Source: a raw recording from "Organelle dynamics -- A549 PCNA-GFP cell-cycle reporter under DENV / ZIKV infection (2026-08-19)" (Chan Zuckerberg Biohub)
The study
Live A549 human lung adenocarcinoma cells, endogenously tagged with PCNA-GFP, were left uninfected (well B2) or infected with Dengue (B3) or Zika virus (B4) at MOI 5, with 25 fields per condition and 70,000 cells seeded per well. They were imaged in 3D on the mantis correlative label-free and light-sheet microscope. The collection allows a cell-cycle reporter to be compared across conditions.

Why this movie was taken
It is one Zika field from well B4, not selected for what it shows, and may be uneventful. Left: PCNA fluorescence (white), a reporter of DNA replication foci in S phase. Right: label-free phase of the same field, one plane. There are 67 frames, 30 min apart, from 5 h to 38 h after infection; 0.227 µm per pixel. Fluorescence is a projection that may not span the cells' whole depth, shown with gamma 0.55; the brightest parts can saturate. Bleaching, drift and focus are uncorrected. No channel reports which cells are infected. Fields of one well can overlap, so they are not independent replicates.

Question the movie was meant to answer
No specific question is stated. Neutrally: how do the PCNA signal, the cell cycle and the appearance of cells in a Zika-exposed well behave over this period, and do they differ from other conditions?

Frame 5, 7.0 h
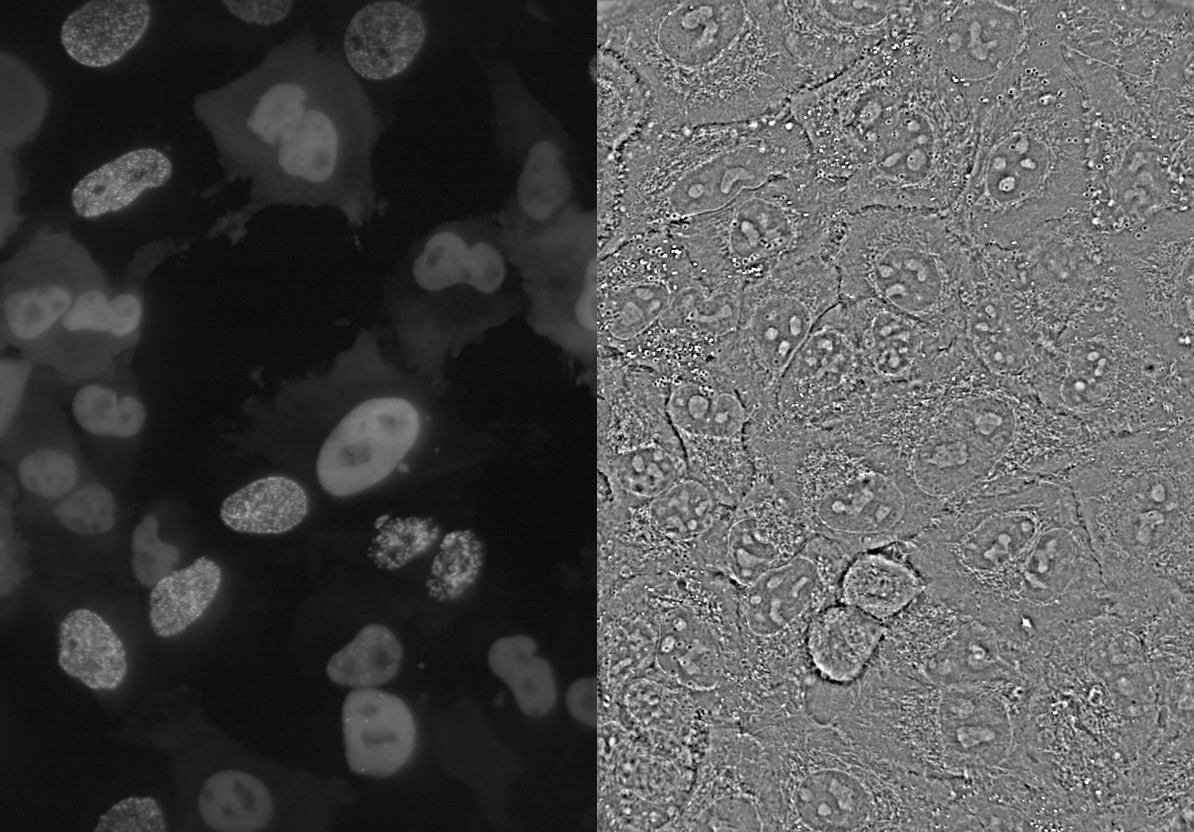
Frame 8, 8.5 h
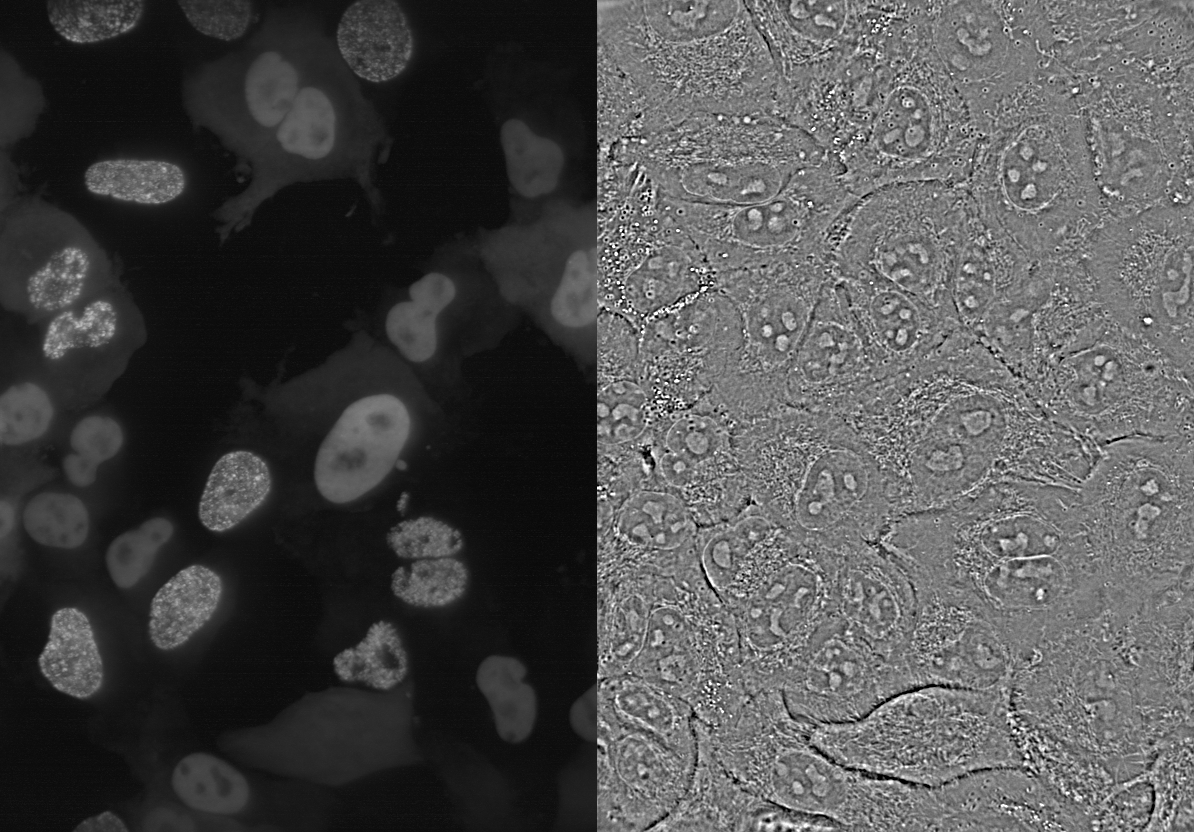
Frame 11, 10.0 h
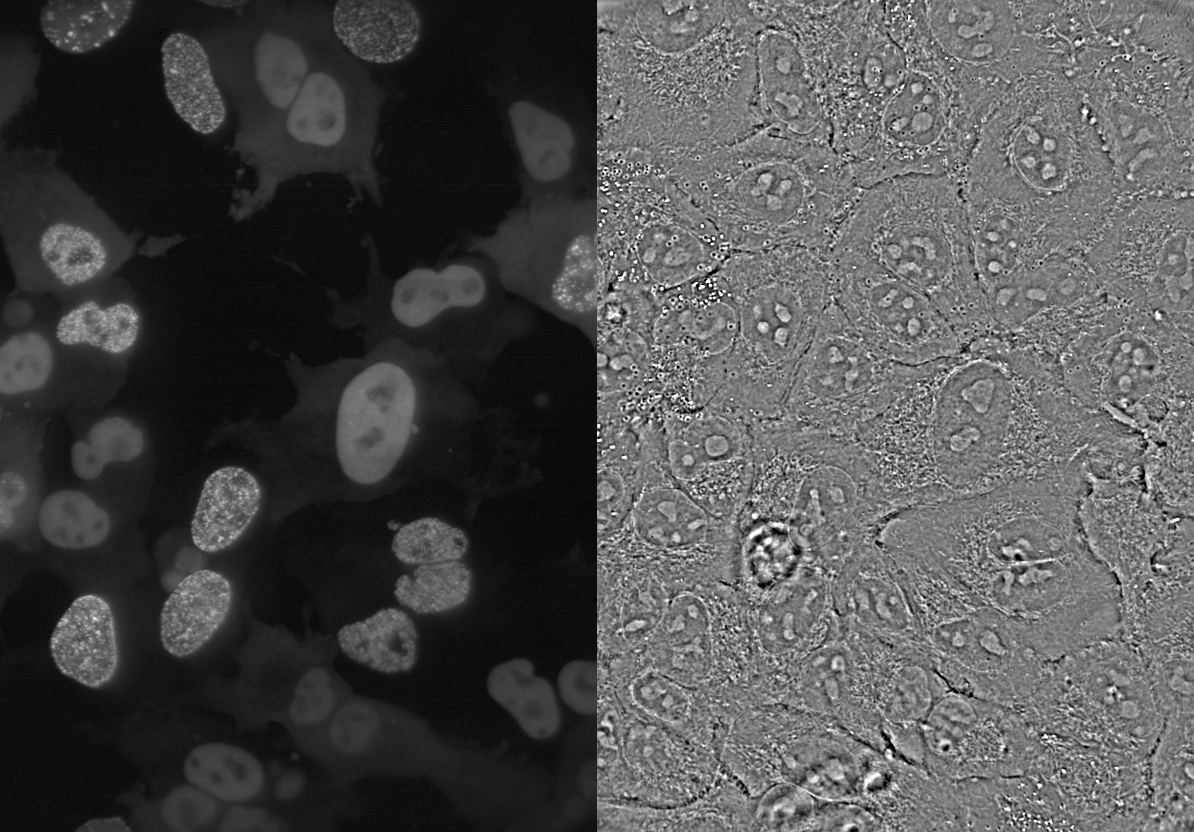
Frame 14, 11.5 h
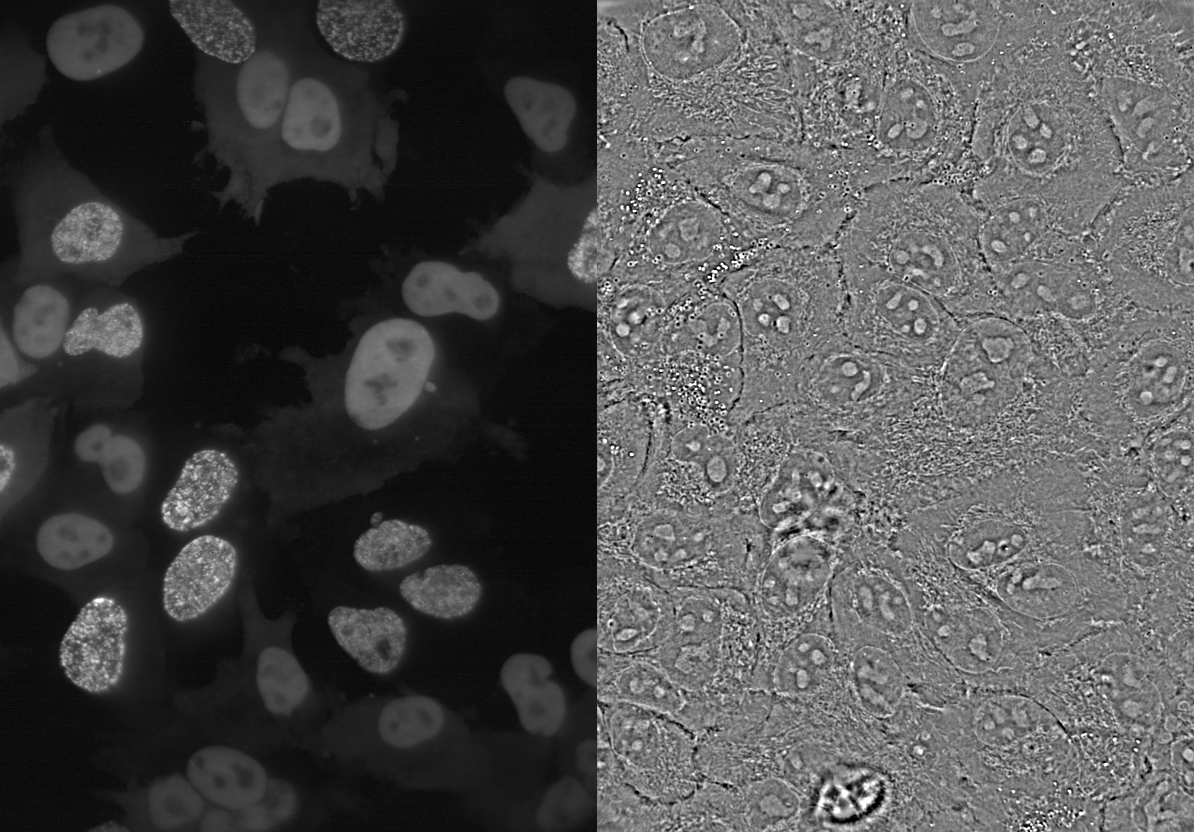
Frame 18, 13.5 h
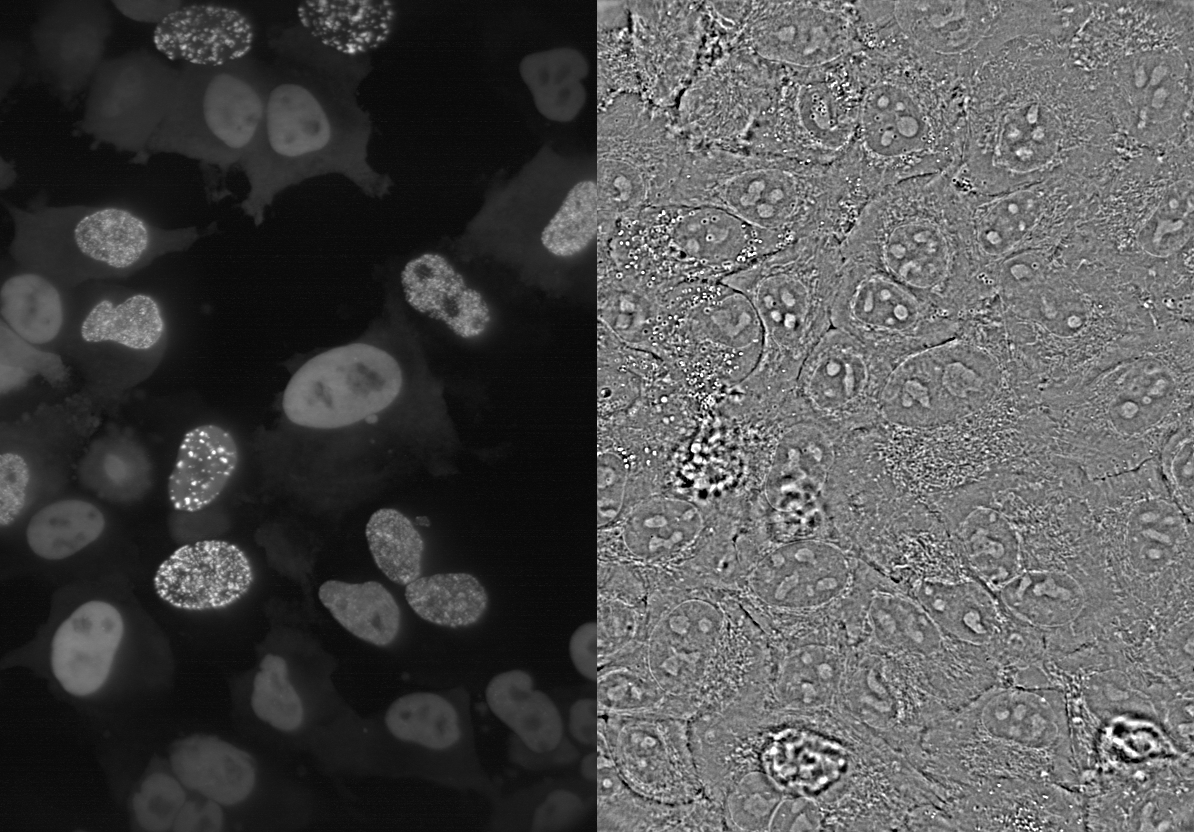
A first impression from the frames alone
A cell that apparently waits about 30 h in G1 survives among dying neighbours, then enters S phase within about an hour of the adjacent cell's collapse. Seen: this nucleus can be followed through nearly all panels from about 7 h. It is smooth throughout and touched by dying-cell remnants near 34 h, then packed with PCNA foci at 37.5-38 h. By position it is probably a daughter of the left-edge division at 5.5-7 h, which would give a G1 of about 30 h. The bottom sisters born at 9.5 h had a G1 of about 4.5 h. Its S-phase entry follows the blebbing collapse of the binucleate neighbour at 36.5 h. Inference: it could be a quiescent, uninfected or interferon-arrested bystander released by lost contact or by signals from dying cells (compensatory proliferation), or a late S-phase entry driven by infection. One case cannot separate these from coincidence.

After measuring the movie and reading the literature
Long-paused cell starts copying DNA beside dying cells
One lung cell in a Zika-exposed dish was followed from its birth through about 31 hours without visible DNA copying and began copying within half an hour of a neighbour's death, but it had not responded promptly to five earlier nearby deaths, so that last death is unlikely to be the trigger, while a slower effect of the accumulated deaths remains untested.

The cell-biological event is real, in one cell. A daughter of a mitosis seen at 5.5-6 h stays in one unbroken visual track, with a smooth PCNA nucleus in every frame, until faint foci appear at 37.0 h and a dense S-phase pattern at 37.5-38 h. Its G1 or G0 is about 31 h, as the reader estimated; an identity swap or missed S phase is not supported. The apparently binucleate neighbour collapses at 36.5 h, one frame before the first foci.

What is untested is the cause: no infection, p21 or CDK2 reporter exists here, and S entry against deaths 2-12 h earlier was not measured.

The fast causal reading is not supported. Reaching S phase from quiescence takes hours (established knowledge), so a signal half an hour before foci is too late. 0 of 5 earlier collapses beside the cell (frames 9, 17, 35, 46, 52) was followed by foci within 2 h. Dead material within 25 um peaked at 34.5 h and barely changed at the 36.5 h collapse. Across three Zika fields, 17 S entries were not near more recent death than smooth nuclei at the same time (p 0.26-0.74), but this test is weak: short look-back, unchecked automatic calls and only two late entries.

Three results count against simple coincidence. Both traced long-G1 Zika cells (2 of 2; the other about 24 h, field_B_4_0043) had corpse debris beside or over them before S entry. The second ranked 0.85-0.88 for rising nearby death. And the longest traced uninfected G1 ending in S was only 16.5 h. Corpse contact in a projection may be overlap. Nuclear PCNA rose before the last death by about 20%, which might mean earlier commitment; two of three reference nuclei rose as much and one did not, so it decides nothing.

The pause has an ordinary precedent. Uninfected sisters waited 11-12 and 14.5-16.5 h, and some uninfected nuclei looked smooth in all sampled frames over 33 h. A549 cells imaged with PCNA and a CDK2 reporter enter spontaneous, reversible, p21-dependent quiescence after mitosis, about a fifth of cells (PMC11876327). Whether Zika or interferon lengthens it cannot be judged from four traces and one well per condition.

I accept the observation and not the inference: most likely spontaneous quiescence exit in a place with many deaths. The dataset record says nothing on this and no paper exists. What remains is one 31 h birth-to-S trace and a slow version of the hypothesis to test in the full set of tracked fields.

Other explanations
1. Slow compensatory proliferation from accumulated death, corpse contact or lost crowding. FOR: heavy death from 27.5 to 34.5 h, i.e. 2.5-9.5 h before foci; 2 of 2 late Zika entries followed corpse contact, and the second ranked 0.85-0.88 for rise in nearby death; apoptotic bodies drive division in zebrafish epithelium (PMC6400930). AGAINST: pooled Zika mean ranks 0.44-0.50, p 0.26-0.74; the target itself ranked 0.06 and 0.46 for rise. The window (about 2.5 h) does not test the slow form. About 15%.
2. Infection or interferon lengthens G1, with late escape; compatible with the best explanation as the cause of the pause. FOR: the two longest traced G1s are in Zika fields; Zika induces type I interferon in A549 (PMC7349056). AGAINST: no infection marker, 4 traces in all, one well per condition. About 12%.
3. Fast trigger by the 36.5 h collapse, as proposed. AGAINST: 0.5 h lag; 0 of 5 earlier deaths followed within 2 h. About 2%.
4. Identity swap, missed S phase or G2: mitosis seen at frames 2-4 and smooth in every later frame. Under 1%.
5. Foci as damage or pre-death clustering: they resemble other S entries, but only 3 frames exist and completion of S is unknown. Low.

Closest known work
Nearest: PMC11876327 (opened): uninfected A549 with mRuby-PCNA and a CDK2 reporter. Same: cell line, PCNA live imaging, some daughters in a prolonged G0/G1 before re-entry, variable duration. Differs: no virus; p21 and CDK2 measured; no neighbour-death analysis in the passages read. What is left as new is only one 31 h birth-to-S trace in a Zika-exposed well.
PMC5364389 (opened): RPE1 with p21-GFP; 21% of G1 cells arrest after mitosis (G1 over 10 h), sisters' G1 lengths only partly correlated (R=0.53). Differs: other cell type, no virus.
PMC6400930 (opened): zebrafish epithelium; engulfed Wnt8a apoptotic bodies make stem cells divide, BrdU up at 20 h. Same: death-to-proliferation idea. Differs: in vivo, over hours.
PMC7349056 (opened): Zika in A549, RIG-I-dependent interferon and protection from apoptosis; passages read give no cell-cycle timing.
Not opened (titles/abstracts only): PMC5464964, PMC8703172, PMC9499537, PMC11578469.

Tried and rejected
Automatic tracking of the target failed or merged in about half of frames 30-60; the every-frame strip was used instead. The pre-S PCNA rise as proof of commitment before the death was dropped: 2 of 3 reference nuclei rose as much, 1 of 3 did not.
At-risk comparison over six movies (phase-texture dead area, level and rise, radii 25 and 41 um, look-back about 2-2.5 h): Zika n=17, mean ranks 0.44-0.50, p 0.26-0.74; Dengue n=9, 0.32-0.48, p 0.17-0.77; uninfected n=18, 0.36-0.50, p 0.14-0.54. Positive control: the texture rises at collapses visible by eye (frames 17, 46, 52). Limits: mitotic rounding and floating debris also raise it, most automatic S-entry calls were not checked by eye, smooth controls may include G2, the cutoff misses the first faint frame of S, only 2 of 17 Zika entries were late, and fields of one well are not independent. It is a weak negative.
PROJECTION AND SAMPLING: these cannot make dense foci appear in a smooth nucleus, but a projection can make a corpse above a nucleus look like contact, faint first foci could be missed, and 30 min sampling leaves the order of collapse and S onset known only to a frame. Compressed display, gamma and shared focus change limit the PCNA intensities.

